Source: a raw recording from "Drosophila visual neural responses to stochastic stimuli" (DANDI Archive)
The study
The authors image neurons of the motion-detection circuit in the optic lobe of living fruit flies viewing visual stimuli, and alter ion channel expression in single cell types to ask how the timing of excitatory and inhibitory inputs sets the speed tuning of motion detection. Tm3 is an excitatory medulla input to the direction-selective T4 cells, which respond to moving light edges.

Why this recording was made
It is one of many, from a female control fly with no manipulation listed; other flies carry RNAi against a calcium or potassium channel in Tm3. Tm3 axons express GCaMP6f (brighter when calcium rises), imaged by two-photon at 930 nm. There is one grey panel. The clip is a 59.69 s excerpt (195 frames, each averaging 4 raw frames, about 0.31 s apart, assuming 13 Hz imaging; the file also gives 3 Hz, taken to be an error), so faster changes are blurred. The stimulus shown during it is not stored. Stored frames appear already motion-corrected: jumps and black margins can come from this and from moving 22 strongly shifted raw frames back. Horizontal stripes or uniform flicker are probably stray stimulus light. Contrast is fixed, bleaching uncorrected, scale unknown, and orientation may be rotated or mirrored. The clip was not chosen for its content and may be uneventful.

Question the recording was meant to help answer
How does calcium in Tm3 axons change over time while an unmanipulated fly views visual stimuli?

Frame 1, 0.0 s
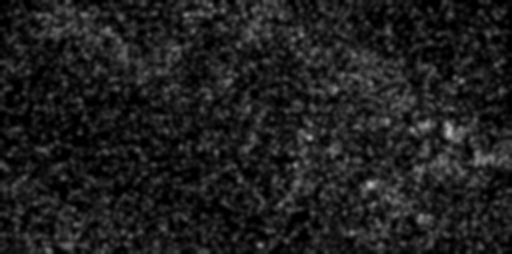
Tm3 neurons carry brightness increases through the medulla of the fly's optic lobe. From other work, photoreceptors drive L1, whose glutamate inhibits its targets; when light rises, L1 hyperpolarises and releases less, so Tm3 is relieved of inhibition and depolarises. Calcium then enters the Tm3 terminals through voltage-gated channels and triggers acetylcholine release onto T4 dendrites in medulla layer 10. T4 compares this fast excitation with differently timed excitatory and inhibitory inputs from neighbouring columns, so the time course of Tm3 output helps set which speeds T4 prefers. Here GCaMP6f reports calcium in the axons of a fly with normal channels, a baseline for the channel knockdowns. The indicator lags the voltage, and averaging to about 0.31 s blurs brief transients further.

At this moment most Tm3 axons appear to hold little calcium: they give a faint, grainy signal close to the photon noise, with weak broad bands that are probably layers of arbor. A few compact spots toward one end of the field are brighter, probably single terminals or clusters of them. They could be more active, better in focus or richer in indicator; one frame cannot separate these, and the stimulus is unknown. Only brightening and decay at the same sites would show activity.

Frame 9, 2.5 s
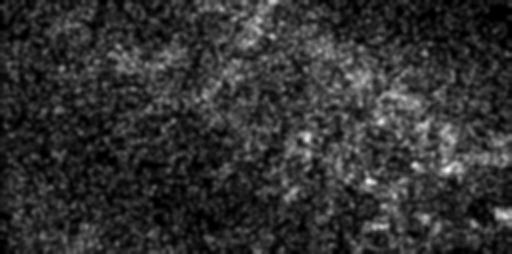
Many Tm3 axons probably take in calcium together, clear it within about a second, then begin to load again. The arbor bands and compact terminals are faint until 0.3 s, strong at 0.9 to 1.2 s, weaker at 1.5 s, near their starting level at 2.2 s and brighter again now. The rise follows the arbors while the region beyond their outer edge stays dark, which argues against uniform stray light. Because sites separated along the layers brighten and fade in step, their columns probably share a drive, such as a brightness increase releasing Tm3 from L1 inhibition. The terminal-rich end stays strong slightly later than the opposite arbors; an edge crossing columns could do this, but so could noise.

The decline suits a transient Tm3 response, with calcium extrusion and buffering outlasting voltage and GCaMP6f unbinding slowing it further. Brain movement through the focal plane could also contribute, since some spots change shape. Without the stimulus, neither rise can be assigned to light.

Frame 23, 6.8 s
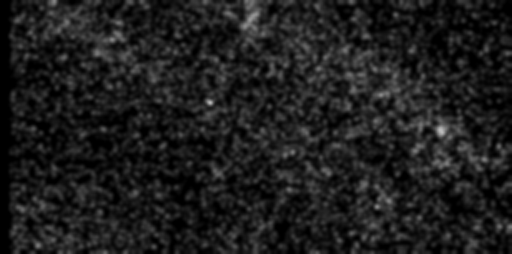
Tm3 axons at the terminal-rich end probably hold calcium raised for about three seconds and then clear it. The rise present at 2.5 s continues with only a small dip at 3.1 s; the outer arbor band and a pair of neighbouring strands are then strongest at 4.3 s and almost as strong at 5.5 s, with a partial fall between, and drop close to their starting level by 6.2 s. The strands keep their arrangement as they rise and fall, which favours calcium over new structures drifting into focus. By 6.8 s they are hard to separate from noise, but the tissue has shifted, so loss of focus may add to that last drop.

The opposite arbors change much less, so this episode is less uniform than the first. The cluster at the far end of the band also peaks at 4.3 s but takes little part in the 5.5 s peak, so its columns may have received weaker drive, or may simply hold less indicator or lie out of focus. Two peaks on a raised level suggest repeated input, with successive influxes summing before pumps and buffers restore low calcium; the missing stimulus leaves this open.

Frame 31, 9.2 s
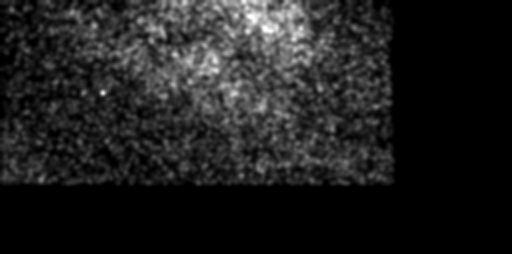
Tm3 axons stay at low calcium for about two seconds, and then the fly's brain probably moves strongly before any new calcium rise can be established. Signal stays low through 8.3 s even though the sideways offset seen at 6.8 s has disappeared, so that earlier decline was probably mainly calcium clearance rather than loss of focus. A few terminals brighten modestly at 7.7 s and fade by 8.3 s, too weakly to be sure of activity.

The arbor pattern is already lost at 8.6 s, while signal is still low, and by 8.9 s the sampled tissue is far displaced and the terminal-rich end has left the imaged area. The arbors that remain in view brighten sharply to 9.2 s, but as diffuse patches that do not match the arrangement seen before the movement. Axons at another depth entering the plane therefore explain the brightening at least as well as influx. Calcium could also be rising, for example through release from L1 inhibition, but with the best terminals out of view this rise should not be counted as activity.

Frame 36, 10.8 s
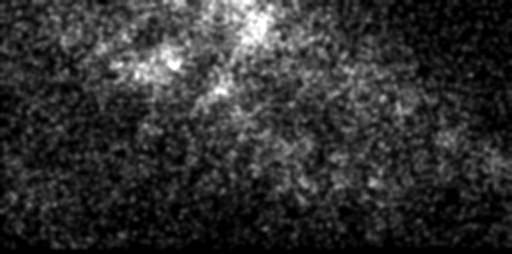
The fly's brain probably moves substantially here, and a set of Tm3 terminals may take in calcium as it settles. From 9.2 to 9.8 s the sampled tissue shifts repeatedly and different strands appear in each frame, with two displaced positions blended at 9.8 s, so brightness changes over this second say little about calcium.

The later rise is a better calcium candidate. Compact sites faint at 10.2 s become very bright at 10.5 s with almost no sideways shift, in the places the far cluster and the opposite arbors held before the movement, then persist in the same arrangement but dimmer at 10.8 s. Nearby arbors brighten less, so a few columns may be driven more strongly, or these arbors may lie nearer the plane than before. However, the tissue jumps back during the 10.8 s frame, so the dimming could be defocus as well as clearance. The terminal-rich end is still partly missing then and cannot be judged.

Such displacement may come from the fly struggling or moving. In other work, active behaviour releases octopamine, which alters the response dynamics of T4 inputs including Tm3; whether that happens here is a guess.

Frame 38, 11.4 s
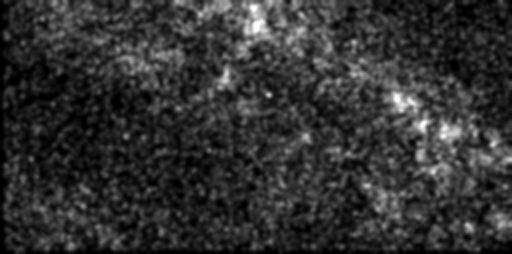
Tm3 axons along the outer arbor band probably already hold raised calcium as the brain settles, while a separate cluster dims. Outer terminals that look faint at 10.8 s are bright at 11.1 s, but part of the terminal-rich end was missing from the 10.8 s frame, where the signal drops to about half beyond a vertical edge through that end, even outside the tissue. Allowing for this, those terminals were probably nearly as bright at 10.8 s, so they need not have loaded in 0.3 s. They stay bright in nearly the same arrangement at 11.4 s, when the sites nearer the middle of the band are strongest, which favours real calcium there over an axon entering focus. The band inside that edge rises only modestly from 10.8 to 11.1 s.

The other cluster dims in both steps to 11.4 s, though it is still well above its earlier quiet level. It could be clearing calcium after a strong influx, but between 10.8 and 11.1 s the tissue shifts slightly and a neighbouring broad patch becomes a thin strand, too fast for growth, so the plane probably cuts that axon differently. Opposite changes in two groups of columns are therefore not established; one raised state seen through a tilting plane explains them more simply.

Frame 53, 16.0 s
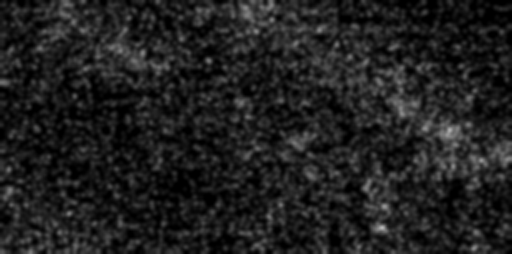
Tm3 axons at the terminal-rich end probably go through another calcium rise and clearance, after a further brain movement. At 12.3 s the tissue is displaced and an oblique strand replaces the paired terminals seen at 11.4 s. By 12.9 s the pair is back with its two parallel processes, probably axons of neighbouring columns, so the plane had moved off them and the change was not activity.

The later rise is a better calcium candidate. From 13.5 to 14.5 s the paired terminals, others along the outer edge and a compact inner site brighten in nearly fixed positions, then most dim by 15.4 s. One of the pair stays bright longer, perhaps because its column is driven longer. Shared light input releasing Tm3 from L1 inhibition would fit, with pumps and buffers then restoring low calcium.

By 16.0 s signal is low across the arbors. The remaining terminal is diffuse and the inner site has lost its compact form, so defocus probably adds to clearance.

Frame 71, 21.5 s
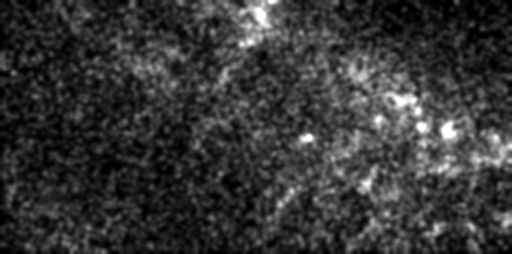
Tm3 axons probably rest at low calcium for nearly four seconds, then load across many columns. Signal stays low from 16.0 to 19.7 s, with one outer terminal remaining visible, perhaps because it holds more indicator. At 17.8 s a thin process and small inner sites are resolved though faint, so low calcium, rather than defocus alone, probably explains much of the quiet period.

The cluster at the opposite end of the outer band brightens first, doubling at 20.0 s together with the process running inward from it. The tissue is displaced in that frame, so focus may contribute, but the cluster is still bright at 20.3 s with the tissue back in place. By 20.6 s the outer terminals and an inner site have brightened while the cluster has partly dimmed, and by 21.5 s all are strong together. Several of these sites were faintly visible in the same places, which favours calcium influx. Tm3 axons in different columns may be released from L1 inhibition in turn by a moving edge, or together but with unequal strength. The arbors farthest from the terminal-rich end change little. Sharper terminals suggest improved focus also contributes, so the size of the rise is uncertain.

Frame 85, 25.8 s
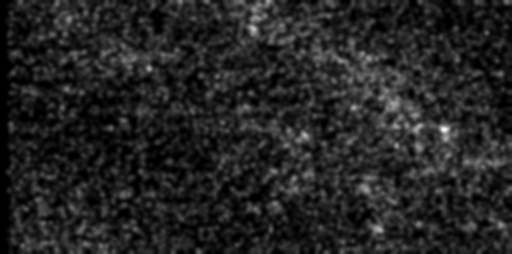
Tm3 axons at the terminal-rich end probably keep calcium raised for about three seconds, with a brief partial dip, and then clear most of it in two steps. Their terminals and an inner site weaken at 22.8 s, while most stay above the earlier quiet level, recover by 23.4 s and stay high until 24.3 s, when the pair, its parallel processes and the inner sites are bright together. The cluster at the opposite end of the band recovers at the same time, so these columns probably share the second drive. Repeated drive arriving before pumps and buffers finish clearing calcium would produce such a plateau.

Between 24.3 and 24.9 s the signal falls by more than half of its rise with little displacement, which favours clearance once drive weakens. It then recovers slightly at 25.2 to 25.5 s, perhaps a last small influx, and at 25.8 s is still a little above the quiet level. One of the pair stays visible again, as an outer terminal did in the previous quiet period, so more indicator or resting calcium now seems likelier than the prolonged drive I suggested at 16.0 s.

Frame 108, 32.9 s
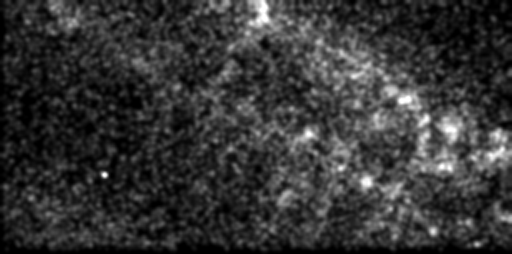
Tm3 axons probably stay at low calcium for a little over four seconds, much like the previous quiet period, and then load again in two steps. The arbors are faint from 26.2 to 30.5 s. One of the paired terminals stays visible throughout, which again fits more indicator or higher resting calcium, and at 30.5 s it and an inner site sharpen while their neighbours stay dim, so a focus change or weak local activity are both possible. From 30.8 to 31.4 s the outer band, the inner sites and the opposite cluster brighten modestly together, then fade by 31.7 s, probably a small first influx.

The larger rise starts at 32.0 s. By 32.9 s the outer terminals, the pair with their processes, the inner sites and the cluster at the opposite end of the band are all bright, while tissue beyond the outer edge stays dark. Several of these sites were faintly in view beforehand, favouring calcium influx, perhaps through shared release from L1 inhibition. The arbors farthest from the terminal-rich end change less. Episodes have now begun at about 0.6, 10.5, 20 and 31 s, so something near a ten-second cycle, such as a repeating stimulus, may set their timing. A small displacement means better focus may add to the rise; decay at these sites would support calcium.

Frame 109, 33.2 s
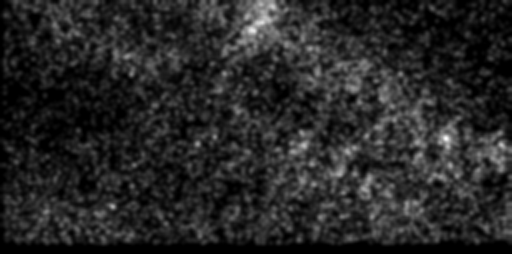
The brain probably moves again just after the Tm3 axons load, so most of this sudden dimming need not be calcium clearance. Between 32.9 and 33.2 s the outer terminals, the pair's processes and the inner sites all fall sharply, but they also lose their compact outlines and are displaced. The cluster at the opposite end of the band spreads into a diffuse patch while staying fairly bright. Clearance alone should dim each terminal in place, whereas a shift in depth, or movement blurred within the averaged frames, would smear it.

Some clearance is possible, since GCaMP6f can report an appreciable decline in 0.3 s, but the earlier falls in this fly took longer and several kept their arrangement. One terminal of the pair remains the brightest spot nearby, again suggesting more indicator or resting calcium. This drop is therefore not the decay that would have supported the 32.9 s rise as calcium influx; that rise remains probable but untested.

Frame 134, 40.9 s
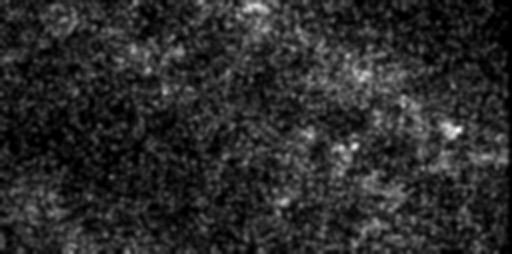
Many Tm3 axons probably hold raised calcium until about 34.8 s, take in a little more near 36 s, and have cleared it by 36.9 s. The brain moves far enough at 33.8 s that the terminals leave the plane, and at 34.2 s the arbors beyond the opposite cluster are unusually bright, probably because depth has changed. The outer terminals and the opposite cluster are bright again at 34.5 s, which confirms that movement caused much of the 33.2 s dimming. The 35.7 s drop is again blurred by displacement. At 36.0 s, nearly back in place, the outer band, the pair and an inner site brighten for about 0.3 s, much more than the opposite cluster, a brief influx or a return to focus. By 36.9 s the persistent terminal is in almost the same place while the outer band and opposite cluster are dim. This is better evidence of clearance, and it supports the 32.9 s rise as calcium influx.

Signal stays low through 39.7 s apart from that terminal, consistent with more indicator or resting calcium there. By 40.9 s the outer band, inner sites and opposite cluster brighten modestly with little displacement, probably a new shared influx, perhaps as L1 inhibition lifts. It comes about ten seconds after the previous onset, so the near-regular timing continues. The persistent terminal's changing outline suggests depth still shifts, so focus may contribute.

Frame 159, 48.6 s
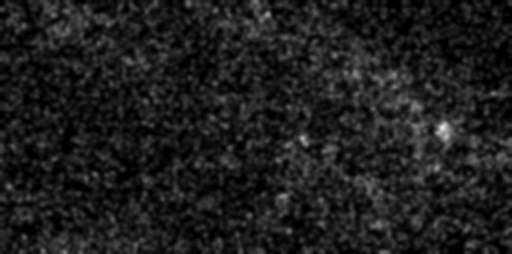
Many Tm3 axons probably keep receiving repeated drive until about 45.8 s, through three rises, and only then return to low calcium. At 42.2 s the outer band, the cluster at its opposite end and several inner sites are brighter, and by 43.4 s most are much dimmer, too fast and too large a fall for bleaching. Focus contributes to both changes: at 42.2 s one inner site is replaced by another compact terminal nearby, which is itself gone by 43.4 s, so the plane probably moved.

The same sites rise again at 44.3 s, dip at 44.9 s, and reach their highest level of this interval at about 45.5 s, when the outer terminals, the pair, both inner sites and a thin process are bright together. Little displacement accompanies these rises, and they recur at fixed places, which favours calcium influx, each wave probably arriving as L1 inhibition lifts again. Most sites have cleared within about a second, by 46.5 s, and signal stays low through 48.6 s, when two inner sites reappear faintly in almost the same places. The persistent terminal stays visible while its neighbours are dim, again suggesting more indicator or higher resting calcium.

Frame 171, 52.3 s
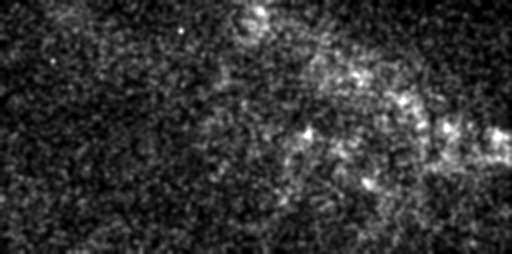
Many Tm3 axons probably remain at low calcium until about 51.1 s, then load across several columns within roughly one second. Counting from 46.2 s the quiet period lasts about five seconds, close to the earlier ones, and the new rise starts about ten seconds after the last, so the alternation stays near-regular. At 51.4 s the outer band, the pair and an inner site are already stronger. By 52.3 s another inner site, the persistent terminal's neighbour and the cluster at the band's opposite end are bright too. An inner site was faintly visible in nearly the same place at 49.8 to 51.1 s, which favours calcium influx over an axon entering focus. Shared release from L1 inhibition would fit, but the arbors farthest from the terminal-rich end again change little.

The persistent terminal also rises, by about half from its level at 51.1 s, so it takes part in the influx from a higher starting signal. It blurs at 51.7 s and sharpens again by 52.3 s, so returning focus probably exaggerates the final step. Decay has yet to test this rise.

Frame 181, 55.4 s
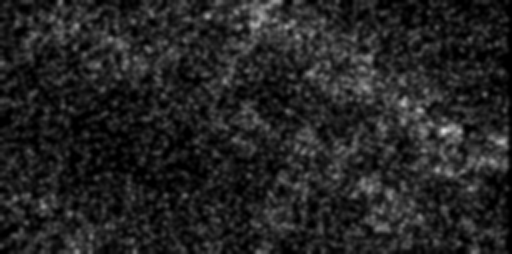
Many Tm3 axons probably carry the calcium rise of 52.3 s to a peak at 53.2 s, lose part of it, reach a second peak of about the same size at 54.2 s, and clear most of it by 55.4 s. At 53.2 s the outer terminals, the pair with their processes and an inner site are brightest. By 53.8 s they are dimmer but still above the quiet level, and an oblique strand meets one of the pair, so a change of depth probably exaggerates that fall.

At 54.2 s the outer band, the persistent terminal and the inner sites brighten again together, probably a second influx before clearance was complete. The cluster at the band's opposite end also brightens, with a process running inward from it, and stays bright through 54.8 s while the outer band falls. That process was faint at 53.8 s and is faint again by 55.4 s along nearly the same line, which favours calcium in an axon driven later or longer than its neighbours, perhaps by an edge reaching its column, though focus could contribute.

By 55.4 s even the persistent terminal is weak, so defocus probably adds to clearance. The overall decay supports the 52.3 s rise as influx.

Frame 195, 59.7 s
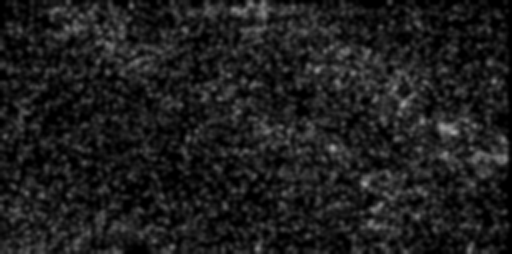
Tm3 axons probably stay mostly at low calcium through the end of the clip, apart from a brief, weak brightening at 57.5 s. At 56.0 s even the persistent terminal nearly disappears, then returns by 56.9 s while the outer band stays dim. Defocus therefore probably deepened the 56.0 s low, while the band itself had little calcium.

At 57.5 s the persistent terminal and an inner site become compact and bright, and the process running inward from the cluster at the band's opposite end reappears. By 58.2 s the inner site and process are faint again. A short shared influx is possible, but the sharper outlines and weak response of the outer band make better focus at least as likely. This also weakens my suggestion that the process was driven late at 54.5 s.

The persistent terminal's neighbour is modestly visible at 58.2 to 59.1 s without a wider rise. Low calcium at the end would fit restored L1 inhibition or absent drive; the missing stimulus cannot separate them.

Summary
Tm3 neurons pass brightness increases to T4 cells. From other work, light hyperpolarises L1, lifting its inhibition of Tm3; calcium then enters Tm3 terminals and triggers acetylcholine release.

In this fly, Tm3 axons probably alternated between about five seconds of repeated calcium rises and about five seconds near rest, on a cycle of roughly ten seconds. Raised episodes ran from 0.6 to 5.8 s, about 10.5 to 15.7 s, 20 to 25.8 s, 30.8 to 36.3 s, 40.9 to 45.8 s and 51.4 to 55.1 s, each holding two or more peaks shared across many columns. Within an episode calcium often fell substantially within a second, presumably through pumps and buffers. The quiet level hardly changed over the minute, so bleaching was small.

Brain movement complicates this account, most strongly from 8.6 to 12.3 s and from 33.2 to 35.7 s. The 9.2 s brightening is probably movement, and part of the terminal-rich end is missing until 10.8 s. By 59.7 s the axons are dim again, with the persistent terminal still visible, so the system ends near its starting state.

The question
The movie answers this in good part. Tm3 calcium rises and falls in many columns together, on a near-regular ten-second alternation. The best evidence is rise and decay at fixed sites, as at 4.0 to 6.2 s, 13.5 to 15.4 s, 23.4 to 24.9 s and 44.3 to 46.5 s.

The stimulus is not stored, but an external cause is likely. Another control fly, recorded over the same part of its session, shows the same episodes. Its finer peaks also match about 0.3 to 0.6 s later, better than when the two records are offset by whole cycles. Background outside the arbors fluctuates more during episodes than between them, as stray stimulus light would; the axons brighten by much more than that light could add. These points favour bouts of changing visual stimulus separated by steady screens. They do not show which light change drove each peak. Averaging, slow GCaMP6f and changing focus still prevent a trustworthy time constant, and one fly cannot set a control baseline.

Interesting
One terminal stays visible while its neighbours are dim, as at 25.8 and 59.7 s, yet it rises and falls with them. It may hold more indicator or higher resting calcium. I am confident that it persists but not of the cause. A calcium-independent fluorophore in the same axons would separate these.

Two control flies share not just the cycle but peaks within episodes. If both saw the same stimulus sequence, individual Tm3 transients could be tied to individual light changes. Confidence is moderate. Recovering the stimulus log, or recording screen light alongside calcium, would test it and give a response time for comparison with the channel knockdowns.

The opposite arbors and the process from the nearby cluster were brightest at about 10.5 and 34.2 s, both just after large brain movements. A shifted imaging depth is the simplest reading; behavioural state, perhaps through octopamine, could also raise Tm3 calcium, with low confidence. Volumetric imaging while tracking leg movement would test it; blocking octopamine release could then test the mechanism.

